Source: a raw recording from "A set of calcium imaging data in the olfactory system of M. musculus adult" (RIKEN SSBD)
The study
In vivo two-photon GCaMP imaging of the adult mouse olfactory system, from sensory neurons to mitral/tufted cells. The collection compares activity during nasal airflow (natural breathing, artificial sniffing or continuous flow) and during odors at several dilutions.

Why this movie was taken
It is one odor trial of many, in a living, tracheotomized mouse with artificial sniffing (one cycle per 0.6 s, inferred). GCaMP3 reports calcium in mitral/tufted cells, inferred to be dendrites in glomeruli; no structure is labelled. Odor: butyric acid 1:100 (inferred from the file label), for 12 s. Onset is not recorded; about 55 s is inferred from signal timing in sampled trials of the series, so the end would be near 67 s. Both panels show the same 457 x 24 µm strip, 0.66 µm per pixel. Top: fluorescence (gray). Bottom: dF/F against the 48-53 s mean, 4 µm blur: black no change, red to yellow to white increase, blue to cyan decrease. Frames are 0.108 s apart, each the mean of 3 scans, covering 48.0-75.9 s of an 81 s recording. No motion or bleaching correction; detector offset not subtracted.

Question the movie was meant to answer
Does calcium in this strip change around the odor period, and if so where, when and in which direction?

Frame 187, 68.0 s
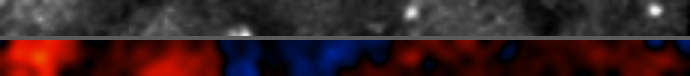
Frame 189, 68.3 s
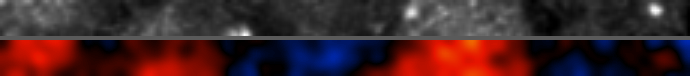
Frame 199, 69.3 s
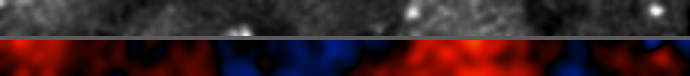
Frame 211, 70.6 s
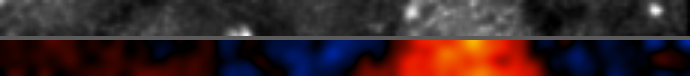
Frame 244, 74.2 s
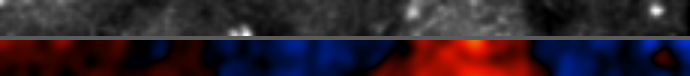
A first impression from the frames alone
A glomerulus responds at odor arrival and again after presumed odor end, but only weakly in between. Frames: the patch peaks near 53% at 56.3 s, shrinks to beats of about 5-16% late in odor, then jumps to 28% at 68.3 s and about 56% by 69.5 s. It still beats at 75.9 s, about 9 s after the inferred odor end. Its strongest activity falls on the presumed rising and falling flanks of odor, so its tuning to concentration may be non-monotonic. Established: sensory neurons that stay depolarized can stop spiking through sodium-channel inactivation, and lateral or presynaptic inhibition can also cap a glomerulus. Inference: at 1:100 the sensory axons, or their release, are suppressed and recover as adsorbed odor thins. Summed crests and raised troughs show the patch is not simply fatigued. The notes say three other trials repeat the pattern. The mechanism is open.

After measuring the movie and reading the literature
One glomerulus rebounds as strong odor apparently ends
In one mouse, one odor-processing unit of the smell center responded strongly when a strong odor arrived, weakened for most of the 12-second exposure, and came back about as strongly right after the odor apparently ended, in all four trials examined.

What is missing comes first: no odor trace, weaker dilution, clean-air valve trial or sensory-axon recording could be examined, so the cause is untested. All four trials are one strip of one mouse, so this is one glomerulus seen four times.

The observation is sound in 4 of 4 trials. Mitral/tufted calcium peaked at 52% dF/F at 56.3 s, faded over about four sniffs, and held a plateau with crests of 15-20% until 67.7 s. Crests then reached 41, 50 and 55% in successive sniffs and were still 36% at 75.6 s. The rebound cycle mean was 2.7-3.7 times the mid-odor mean, and the gray panel alone gives 2.9-3.9.

Projection, averaging or excerpting are poor explanations. The strip is a single plane; averaging three scans blunts peaks but barely biases phase in simulation. The excerpt ends at 75.9 s, so the rebound's end is unseen. Drift is at most 0.3 um in three trials; trial 19 moves up to 1 um, yet the effect is the same.

What drives the late beats? Before odor the target leads the right glomerulus by 47-71 ms in each sniff. This becomes 150-160 ms during odor and stays at 140-162 ms afterwards. The late beats therefore keep the odor phase, which favors lingering odor over simple airflow rebound. The target is also first or tied-first to respond. I infer a sensitive glomerulus with non-monotonic tuning, about 55% likely.

Some measurements do not help. The right glomerulus's own phase does not clearly return to its pre-odor value, so it is not a clean control, and small errors in sniff frequency limit comparisons across time. The phase does not shift consistently later after offset, as a weaker stimulus would predict. The left region bumps near odor end in two trials, so a valve event is not excluded.

Inhibition also remains open. The right and ridge regions collapse around the rebound in every trial, as release from inhibition predicts. Against it, the mid-strip patch never recovers, and the left glomerulus outlasts the target's rise in three of four trials. Target-right fluctuation correlations differ in sign and decide nothing. Sensory-neuron depolarization block is plausible but indistinguishable here from reduced release or adaptation.

The nearest opened paper shows glutamate input changing from steady sniff-linked transients to strong adaptation as concentration rises; another finds nearly half of mitral/tufted glomeruli non-monotonic. What remains new is the sequence within one exposure and the kept sniff phase. The probable source paper was unreadable and may plot it.

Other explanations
1. Release from inhibition by other glomeruli, about 25% as main cause (it could also create the best reading's non-monotonicity). For: right and ridge regions collapse just before or in the same sniff as the rebound in 4/4; inhibition models predict non-monotonic sensitive glomeruli. Against: the mid-strip patch does not recover by 76 s (4/4); the left glomerulus half-falls after the target's half-rise in 3/4, but before it in trial 16 (68.14 vs 68.25 s). Cycle-by-cycle correlation of target and right is uninformative: -0.33, 0.19, 0.59, 0.86 mid-odor, and 0.06-0.56 before odor.
2. OFF response or rebound with odor gone, about 10%. For: OFF mitral and juxtaglomerular responses exist. Against: over 7 s of sniff-locked beats at odor phase.
3. Fast adaptation or synaptic depression with fast recovery, about 10% without residual odor. Slow fatigue fits poorly with recovery in 2-3 sniffs.
4. Valve, flow or contaminant event at odor end: about 10%. For: the left region bumps near 67 s in 2/4 trials (to 0.59 in trial 19, which also moved, and 0.43 in trial 20). Against: no bump in the other two, and the right glomerulus's beats do not exceed pre-odor amplitude (4/4).
5. Motion, focus, bleaching or display artefact as the cause: under 2%.

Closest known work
Nearest, PMC8059884 (opened, passages read): glutamate onto mitral/tufted dendrites in mouse. Many glomeruli give consistent inhalation-linked transients at low concentration that become highly adapting at high concentration; in its example the most sensitive glomerulus adapts more at 1:10 than at 1:1000. Same: fade at high concentration, in presynaptic glutamate. Differs: 2-8 s odors and separate concentrations; no recovery after odor end in the passages read. What is left as new: the peak, fade and rebound around one 12 s exposure, and the kept sniff phase.
PMC11908152 (opened, passages read): nearly half of mitral/tufted glomeruli rise then fall with concentration, more so when sensitive; modelled by inhibition. Differs: separate trials; the authors say the drop is not rapid adaptation; no rebound in the passages read.
PMC7198493 (opened, passages read): mouse sensory neurons silenced by sustained depolarization, mainly without OMP. No glomerular rebound.
PMC9925048 (opened, passages read): locust receptor neurons with an offset motif, inhibited during odor, no onset peak.
PMC4219419 (opened, passages read): occasional mitral OFF responses, none in nearly 1000 external tufted pairs. PMC3578271 (opened, passages read): OFF juxtaglomerular cells. PMC6397952 (opened, passages read): mitral/tufted cells selective for concentration decrements.
PMC8474650 (opened, passages read): mitral/tufted adaptation. PMC4585128 (opened, one passage): 30 s habituation. PMC8369031 and PMC12236928 (opened, passages read): background.
PMC3761593 (odor afterimage): not in the open collection, not read; a relevant unread lead that could reduce novelty.

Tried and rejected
Rejected as cause: motion or bleaching; spread from a neighbor (rebound within columns 398-527); color decoding (gray panel alone gives the same ratios); frame averaging as the source of the phase shift (simulation).
Withdrawn on rechecking: a small phase lag after offset (sign splits 2/2 relative to the right glomerulus); the right glomerulus's return to airflow phase; positive target-right correlation as evidence against inhibition (pooled 0.54 in a check splits -0.33 to 0.86 by trial); the left glomerulus being still active in every trial (3/4 only).
Failed: other trials, source paper searches, first script.

